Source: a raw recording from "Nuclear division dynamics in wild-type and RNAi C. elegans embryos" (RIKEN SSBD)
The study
A collection of 3D time-lapse recordings of early C. elegans embryos, either wild type or with one gene silenced by RNAi, made to measure nuclear division dynamics.

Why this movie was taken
It is one recording of many, not picked for what it shows, and may be uneventful. In this embryo pie-1 (Y47D3A.d) was targeted by RNAi; how well the silencing worked is not recorded. Another pie-1 RNAi embryo and several wild-type (N2) embryos are in the same record. Imaging is label-free DIC: there is no fluorescent marker, and grey levels reflect optical relief, not the amount of any molecule. The six panels are six focal planes of the same embryo, 3.5 µm apart, in reading order; a nucleus can pass from one panel to the next, and the same nucleus may show in neighbouring panels. Scale 0.158 µm per pixel. 180 frames, 40 s apart, 0 to 119.3 min from the start of recording; time since fertilisation is not recorded. Anterior is not marked. Frames were shrunk and each divided by its median brightness, so overall brightness changes over time are not meaningful. 21 frames are missing and black; these are gaps in the copy, not events.

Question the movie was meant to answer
In an embryo treated with pie-1 RNAi, when and where does each nucleus divide, and how do timing, order and position compare with wild type?

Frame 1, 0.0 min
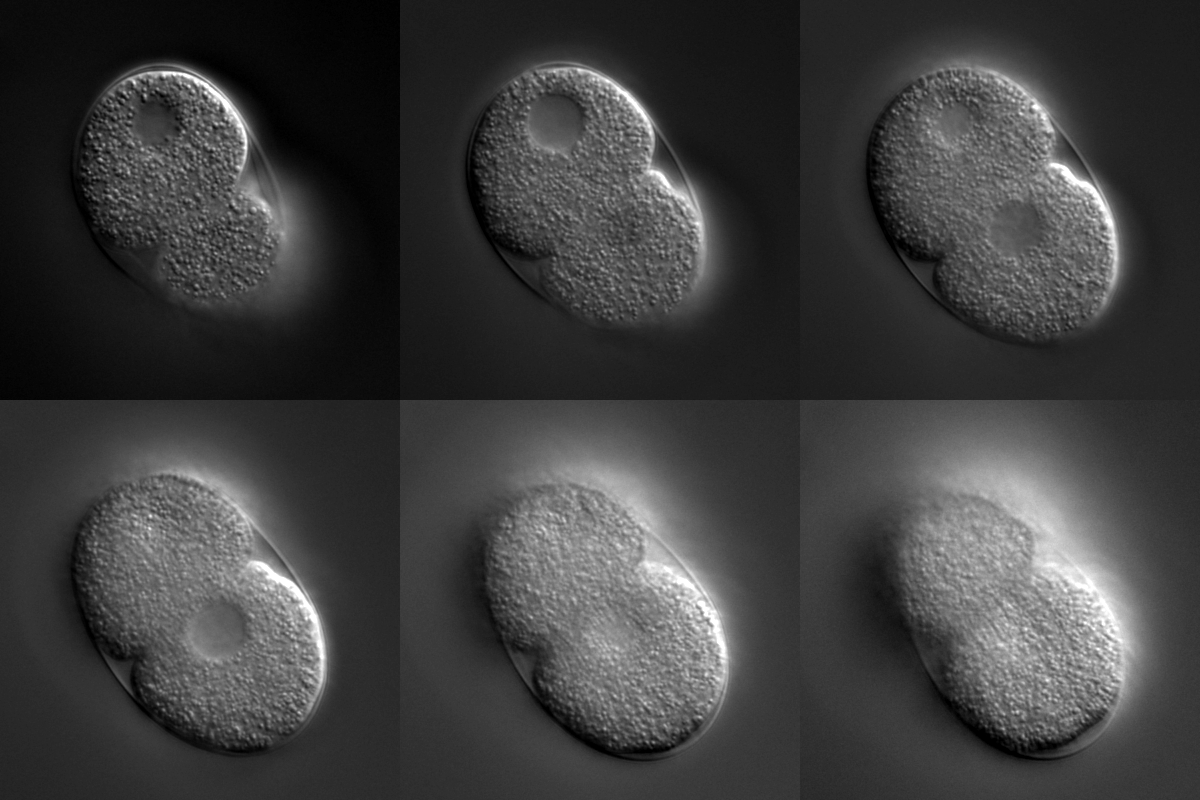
The *C. elegans* zygote runs its first cell cycles on maternal mRNA and protein and divides unequally. PAR polarity should place the first spindle off-centre to give a larger anterior AB and a smaller posterior P1, after which AB divides first. PIE-1, a maternal zinc-finger protein, normally segregates into the P cells and blocks RNA polymerase II transcription there. In known *pie-1* mutants, P2 adopts an EMS-like somatic fate, so the first divisions should look near normal and any timing change would probably come later, among P2's descendants.

This embryo is most likely still one cell, in pseudocleavage. The cortex pinches the middle from both sides, but granular cytoplasm runs between the halves with no clear membrane across. Two round, yolk-free nuclei with intact outlines, probably the pronuclei, are unequally placed: one lies near a pole, the other just past the constriction in the opposite half, in deeper planes.

A two-cell embryo would normally have a complete partition and more central nuclei. I read the polar nucleus as the sperm pronucleus, marking the probable posterior, and the other as the oocyte pronucleus migrating toward it; their meeting would confirm this.

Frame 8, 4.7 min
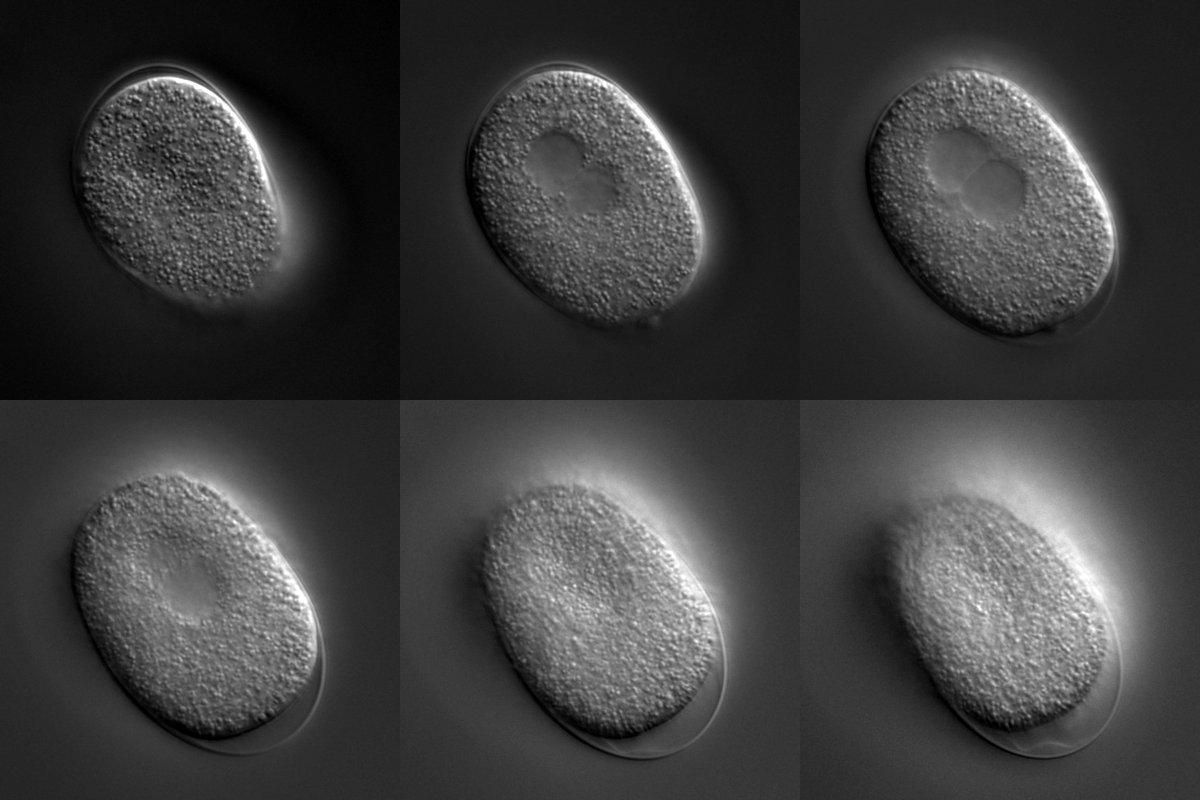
The pronuclei have met and the zygote has relaxed out of pseudocleavage, which confirms a one-cell embryo and puts the posterior at the pole where the sperm pronucleus began. The oocyte pronucleus crossed the constriction while the sperm pronucleus moved inward, and they were touching in the posterior half by 2.7 min. In wild-type zygotes, dynein pulls the oocyte pronucleus along microtubules from the sperm centrosomes, probably the case here too. Both envelopes still look intact, with a straight boundary between the pronuclei, so mitosis has not visibly begun.

The furrow outlasted contact, flattening on one side before the other and disappearing by 4.7 min, presumably as cortical actomyosin tension fell. The rounded zygote has also drawn back from the eggshell at the anterior pole.

This sequence is normal for wild type, as expected if PIE-1 matters later. The pair should next move toward the centre and rotate its centrosome axis; neither step is evident yet.

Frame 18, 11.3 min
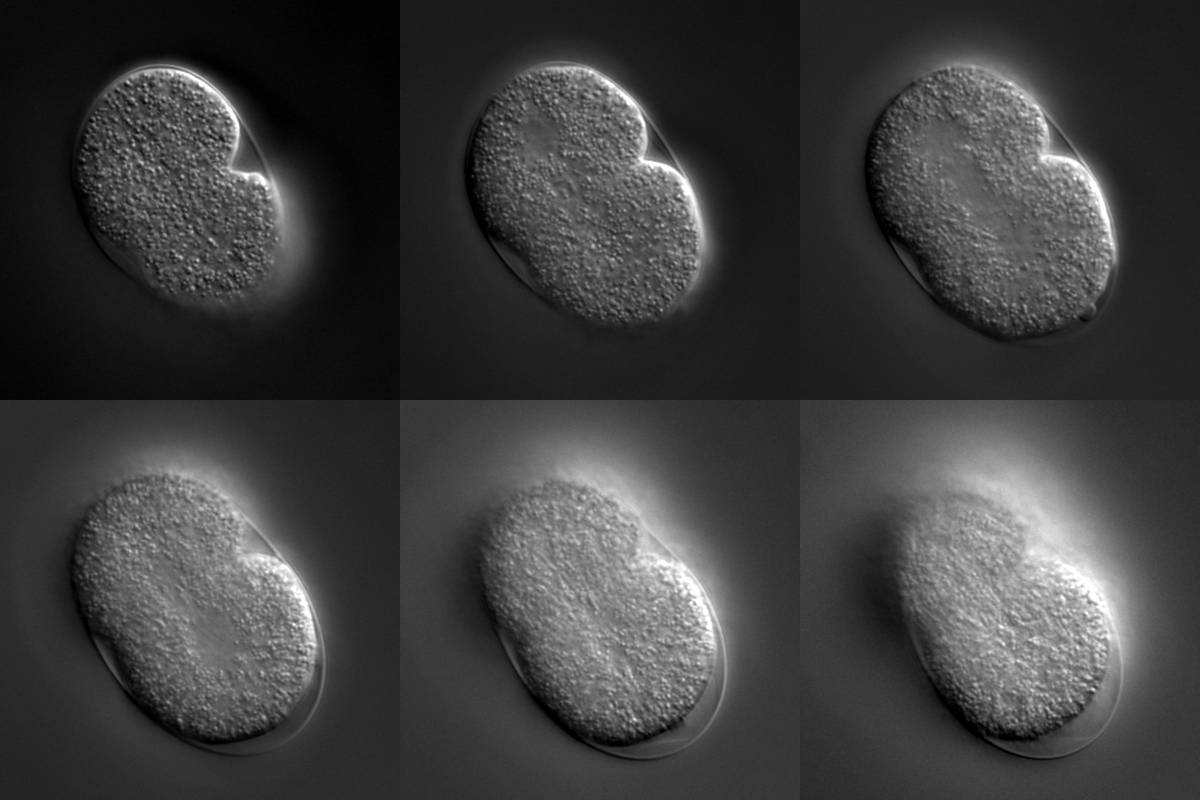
The zygote has passed through its first mitosis and is now cleaving. By 6.0 min the joined pronuclei had moved to the cell centre and turned side by side across it. Their shared boundary ran roughly along the long axis by 6.0–6.7 min; because wild-type centrosomes sit at its ends, the spindle axis was probably aligned by then, presumably by dynein pulling on astral microtubules.

The pronuclei shrank by 8.0 min and lost clear outlines by 9.3 min, consistent with envelope breakdown. Yolk granules were then excluded from a lengthwise spindle region, elongated by 10.0 min. Two clear zones toward opposite poles now suggest late anaphase or telophase, with the anterior zone lying deeper.

The furrow appeared after 10.0 min, deep on one side and shallow on the other. In wild type, anillin and septins promote such one-sided actomyosin ingression. It lies slightly toward the presumed posterior, fitting a larger AB and smaller P1, although the partition is incomplete. Nothing here looks abnormal.

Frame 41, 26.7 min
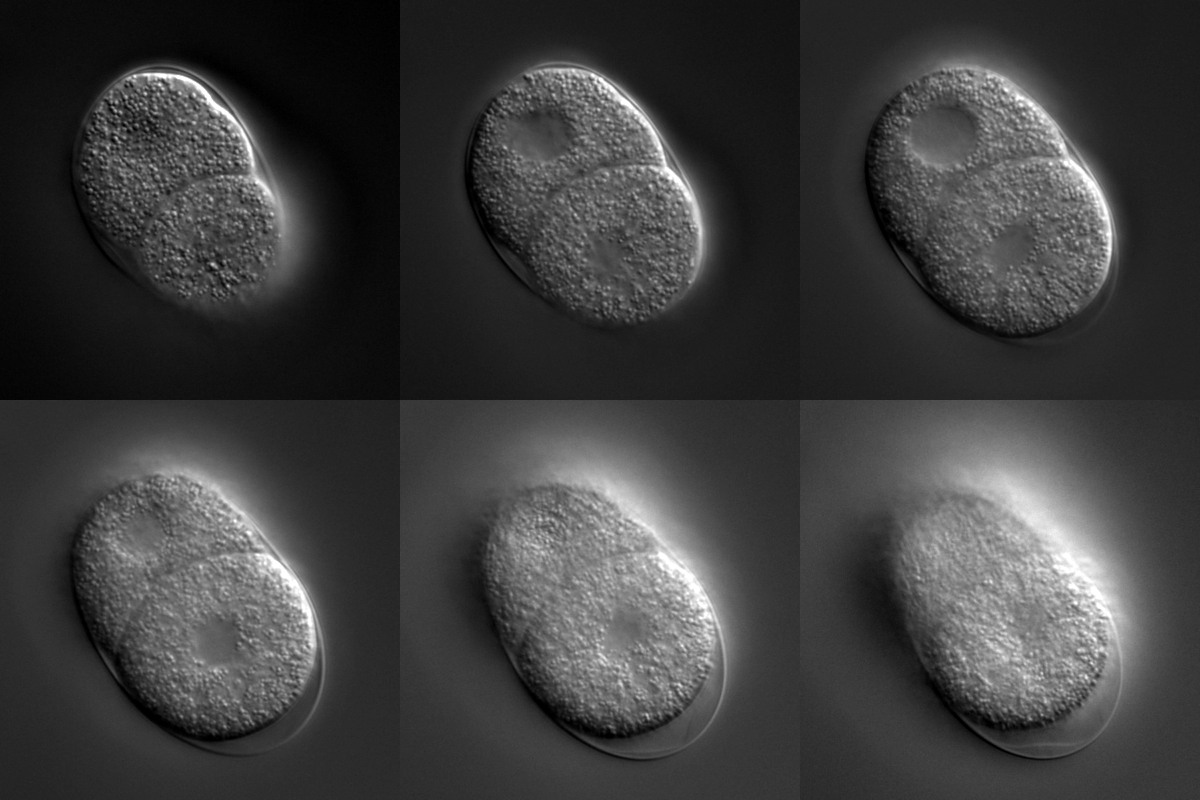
The embryo has completed its unequal first division, and AB is now entering mitosis ahead of P1. The furrow cut in from both sides by 14.0 min, and a partition is clear by 18.7 min. Daughter nuclei reformed as round, yolk-free discs and grew through interphase.

AB, the larger anterior cell, still had a sharply outlined nucleus at 24.0 min. Its outline is now shrunken and ragged, suggesting envelope breakdown, while P1's nucleus remains large, round and smooth. In wild type, PAR-dependent differences, including more PLK-1 and CDC-25 in AB and stronger checkpoint delay in P1, produce this lag.

AB's clear region is still compact and spans about as many focal planes as the intact nucleus did, so the direction of its spindle cannot be read yet; separating chromosomes would show it.

The daughters first rounded apart, then pressed together. AB now bulges into P1, probably because its cortex stiffens for mitosis. Size and order look normal, as expected if *pie-1* acts later.

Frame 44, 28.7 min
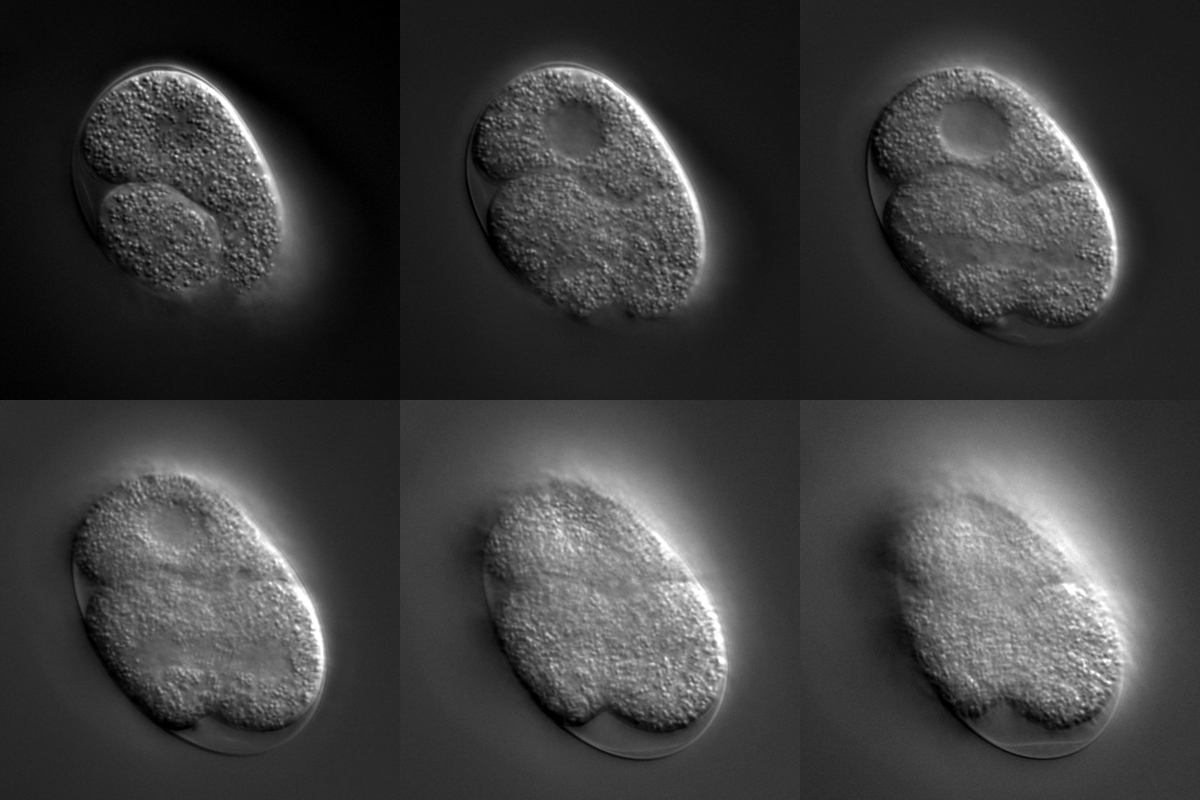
AB has gone through anaphase and is cleaving, while P1 is still before envelope breakdown with a large, round, smooth nucleus. AB's yolk-free centre spread into a less distinct patch at 27.3 min, then became a granule-poor band across the cell at 28.0 min, probably the elongating anaphase spindle. By 28.7 min a furrow cuts in from the anterior end, and P1 sends a wedge into the notch on the opposite side; separation looks furthest along in the shallowest planes. The band lies within the middle planes, so the spindle runs across the view rather than along it.

The spindle is oblique to the long axis, and the AB–P1 boundary and P1's nucleus have shifted with it. In wild type, the confining eggshell and cortical flows skew AB's spindle. The daughter nearer P1 would probably become ABp, marking future dorsal. The AB-first order is kept, so no *pie-1* effect is evident.

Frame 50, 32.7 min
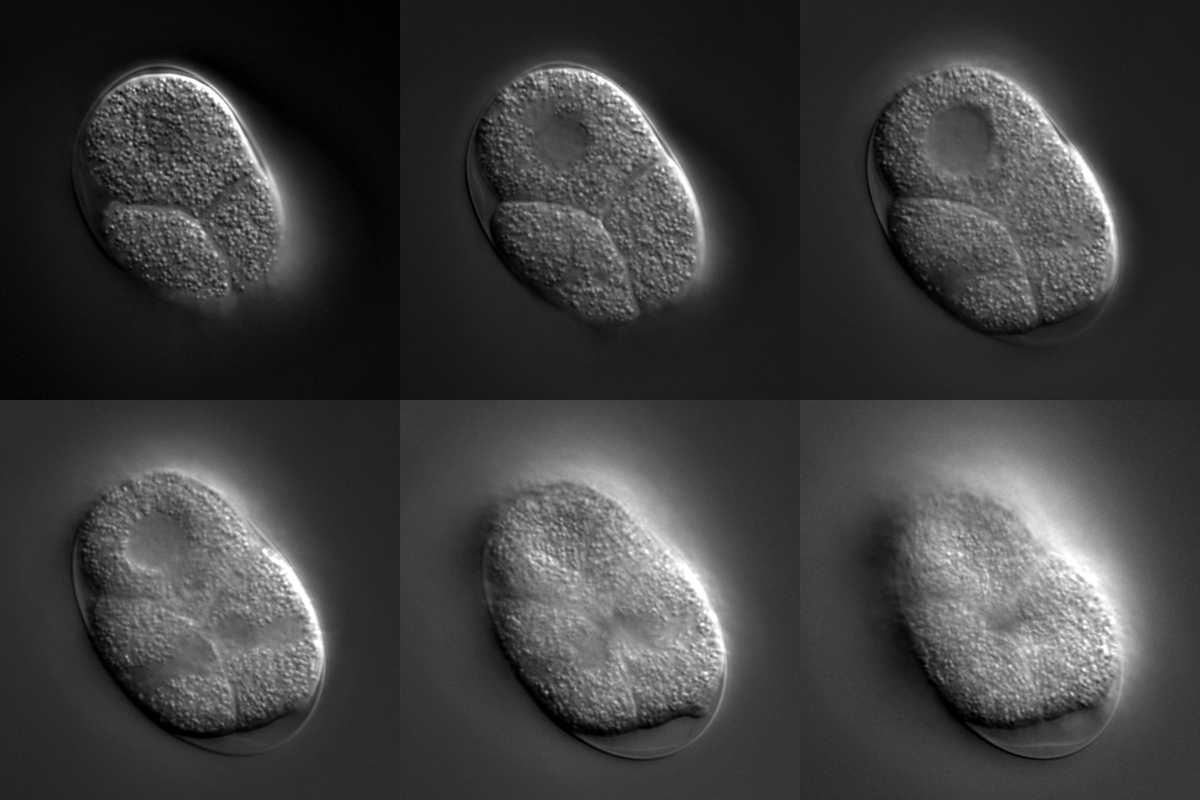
AB has finished dividing, giving a three-cell embryo whose P1 is still preparing for mitosis. The furrow, already deep at 29.3 min, has become a partition by 31.3 min. The daughters then flatten against each other and the anterior notch closes, probably as their mitotic cortical tension falls. Yolk-free patches near their shared boundary are probably reforming nuclei.

P1's nucleus is still as clear of yolk as it was at 28 min, so its envelope probably remains intact, in late prophase at most.

One AB daughter has advanced posteriorly along P1's flank while the other has slipped slightly anteriorly, so my suggestion that the daughter then nearer P1 would become ABp is now uncertain.

P1 has outlasted AB's envelope breakdown by 5–6 min already. In wild type P1 trails by only about 2 min [PMC7859328]; both N2 recordings measured gave 1–2 min, and the other *pie-1* RNAi embryo about 2 min. The long lag is thus peculiar to this embryo rather than a shared result of *pie-1* RNAi; a cooler stage or a replication delay could cause it.

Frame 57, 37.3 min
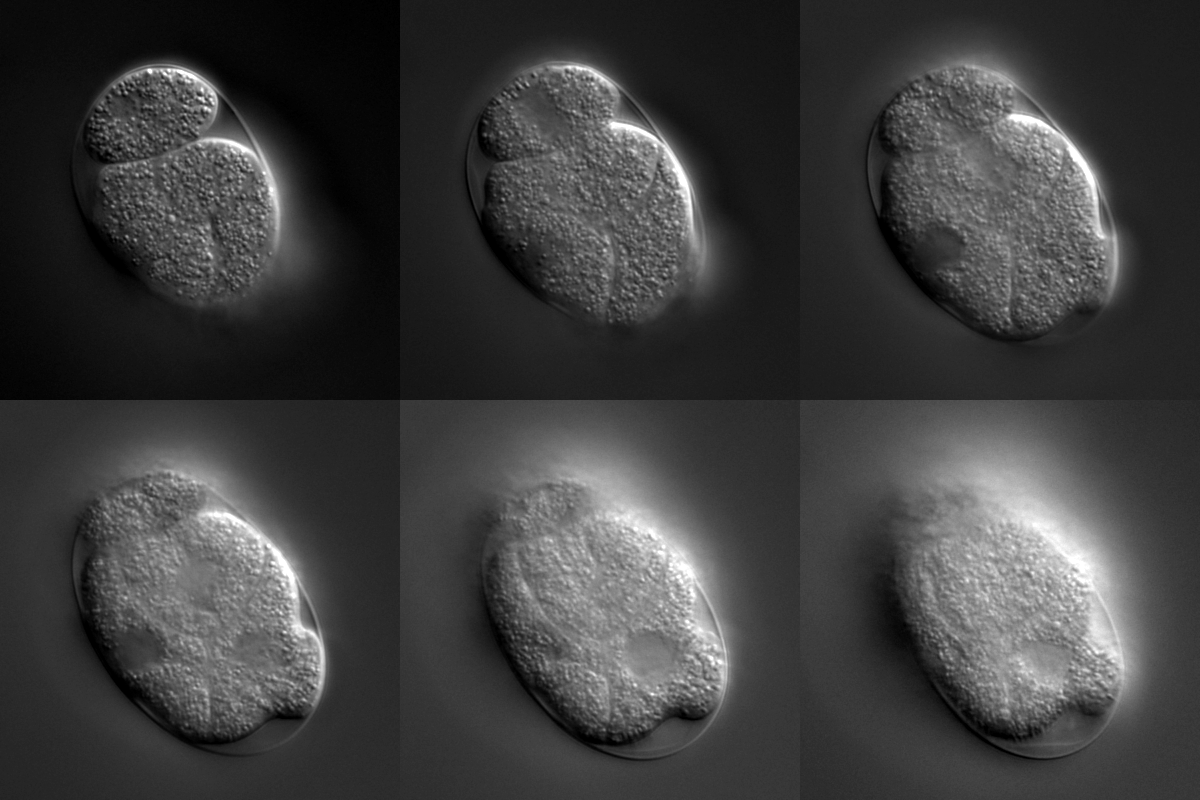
P1 has gone through mitosis and has cleaved, or nearly so, into EMS and a smaller P2 at the posterior, making a four-cell arrangement. Its nucleus kept an outline through 33.3 min, faded at 34.0 and was only a ragged patch by 34.7, so I date envelope breakdown to about then. Furrows indented both flanks by 36.0 min. P2 is now clearly separated in the shallowest planes, but the clear zone near the junction suggests cleavage may be unfinished deeper. P2 lies shallower than EMS, so the spindle was probably tilted in depth.

The two AB daughters have round, enlarged interphase nuclei, which moved apart from their shared boundary. EMS reaches between these cells; which one is ABp remains unclear.

P1's breakdown and furrow trail AB's by about 7 min, against about 2 min between the same furrows in an N2 embryo and 3 min in the other *pie-1* RNAi embryo. In wild type, replication-checkpoint activity lengthens P1's cycle preferentially [PMC7859328], so replication stress could explain a lag that cooling alone would stretch less. P2's smaller size suggests intact P1 polarity, as expected even without PIE-1.

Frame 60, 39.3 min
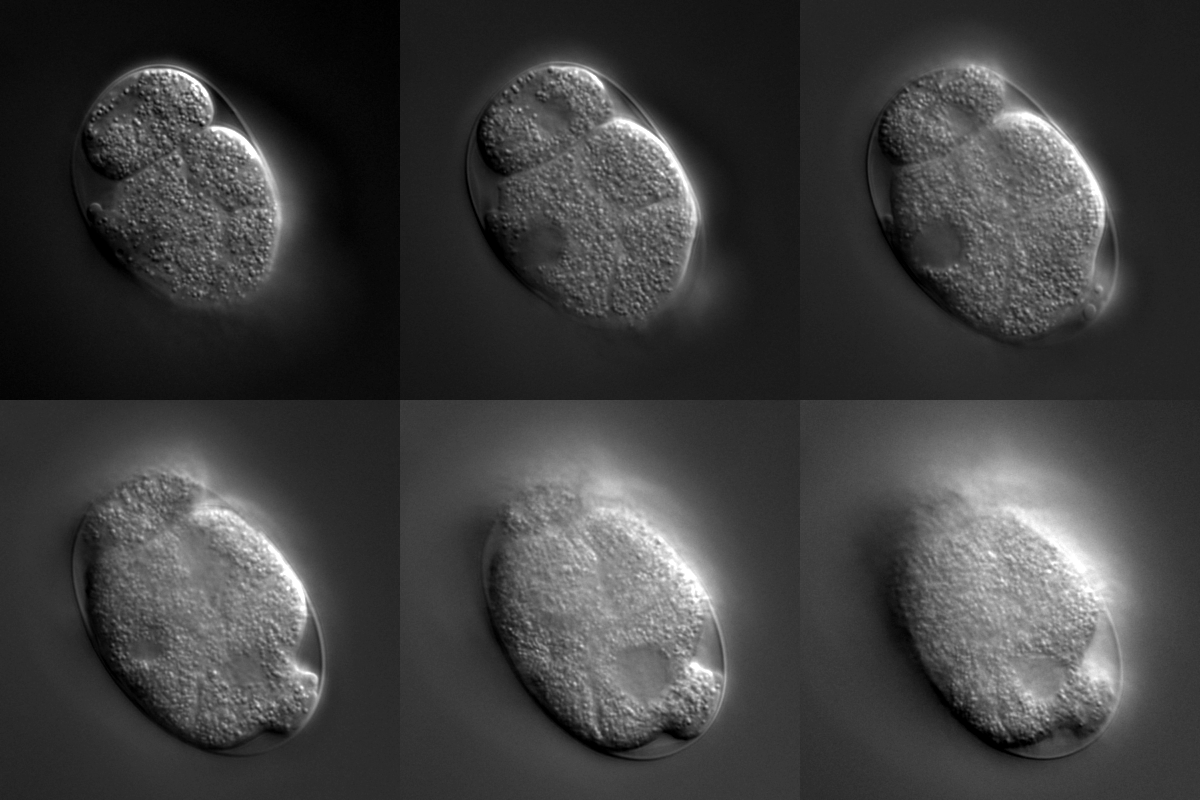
P2 and EMS have now separated through more of their depth, and the four cells are settling into their contacts. The granule-poor bridge seen at the P2–EMS junction at 37.3 min is crossed by a boundary in the upper-middle planes from about 38.0–38.7 min. P2 keeps a small yolk-free patch, probably its nucleus reforming; EMS's clear zone is vaguer.

One AB daughter now borders P2 in the shallower planes beside EMS, and its nucleus has shifted a plane or so shallower. This makes it the likelier ABp and the other ABa, settling my earlier uncertainty provisionally. In wild type, P2 signals ABp through Notch and EMS through Wnt; DIC shows neither. Both AB nuclei remain round, in interphase.

The presumed ABa carries a granular, nucleus-free lobe that narrows and sharpens, probably a cortical protrusion into free eggshell space. Its cause, and any link to *pie-1*, is unclear.

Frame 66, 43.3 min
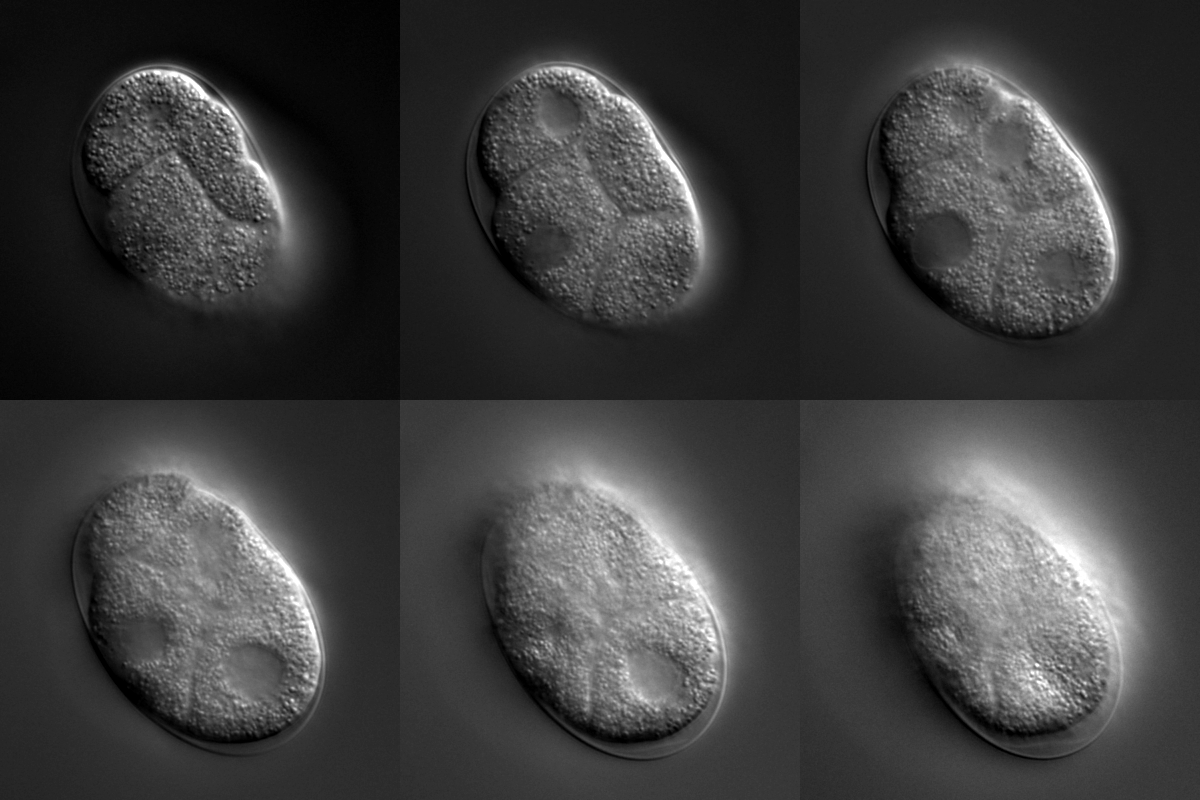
The embryo has settled into a compact four-cell arrangement with all four cells in interphase. P2 and EMS have rebuilt their nuclei: P2's small yolk-free patch became a round nucleus by about 42 min, and a clear nucleus stands out in EMS by 42.7–43.3 min, close to their shared boundary. Nuclear import and chromatin decondensation presumably drive this swelling. The AB daughters' nuclei remain larger and smooth-edged, consistent with their earlier division, and neither shows envelope breakdown.

The notch between P2 and EMS has closed as the sisters flattened together, probably through adhesion and falling cortical tension after cytokinesis. EMS now stretches along one flank, opposite the cell I called ABp. That cell keeps a long, straight contact with P2, which supports the naming.

ABa drew its lobe back in by about 41 min, and its nucleus came to lie shallower, so the lobe was transient and gives no evidence of a *pie-1* effect. DIC cannot show whether P2 is now transcribing, so P2's next division is the useful test.

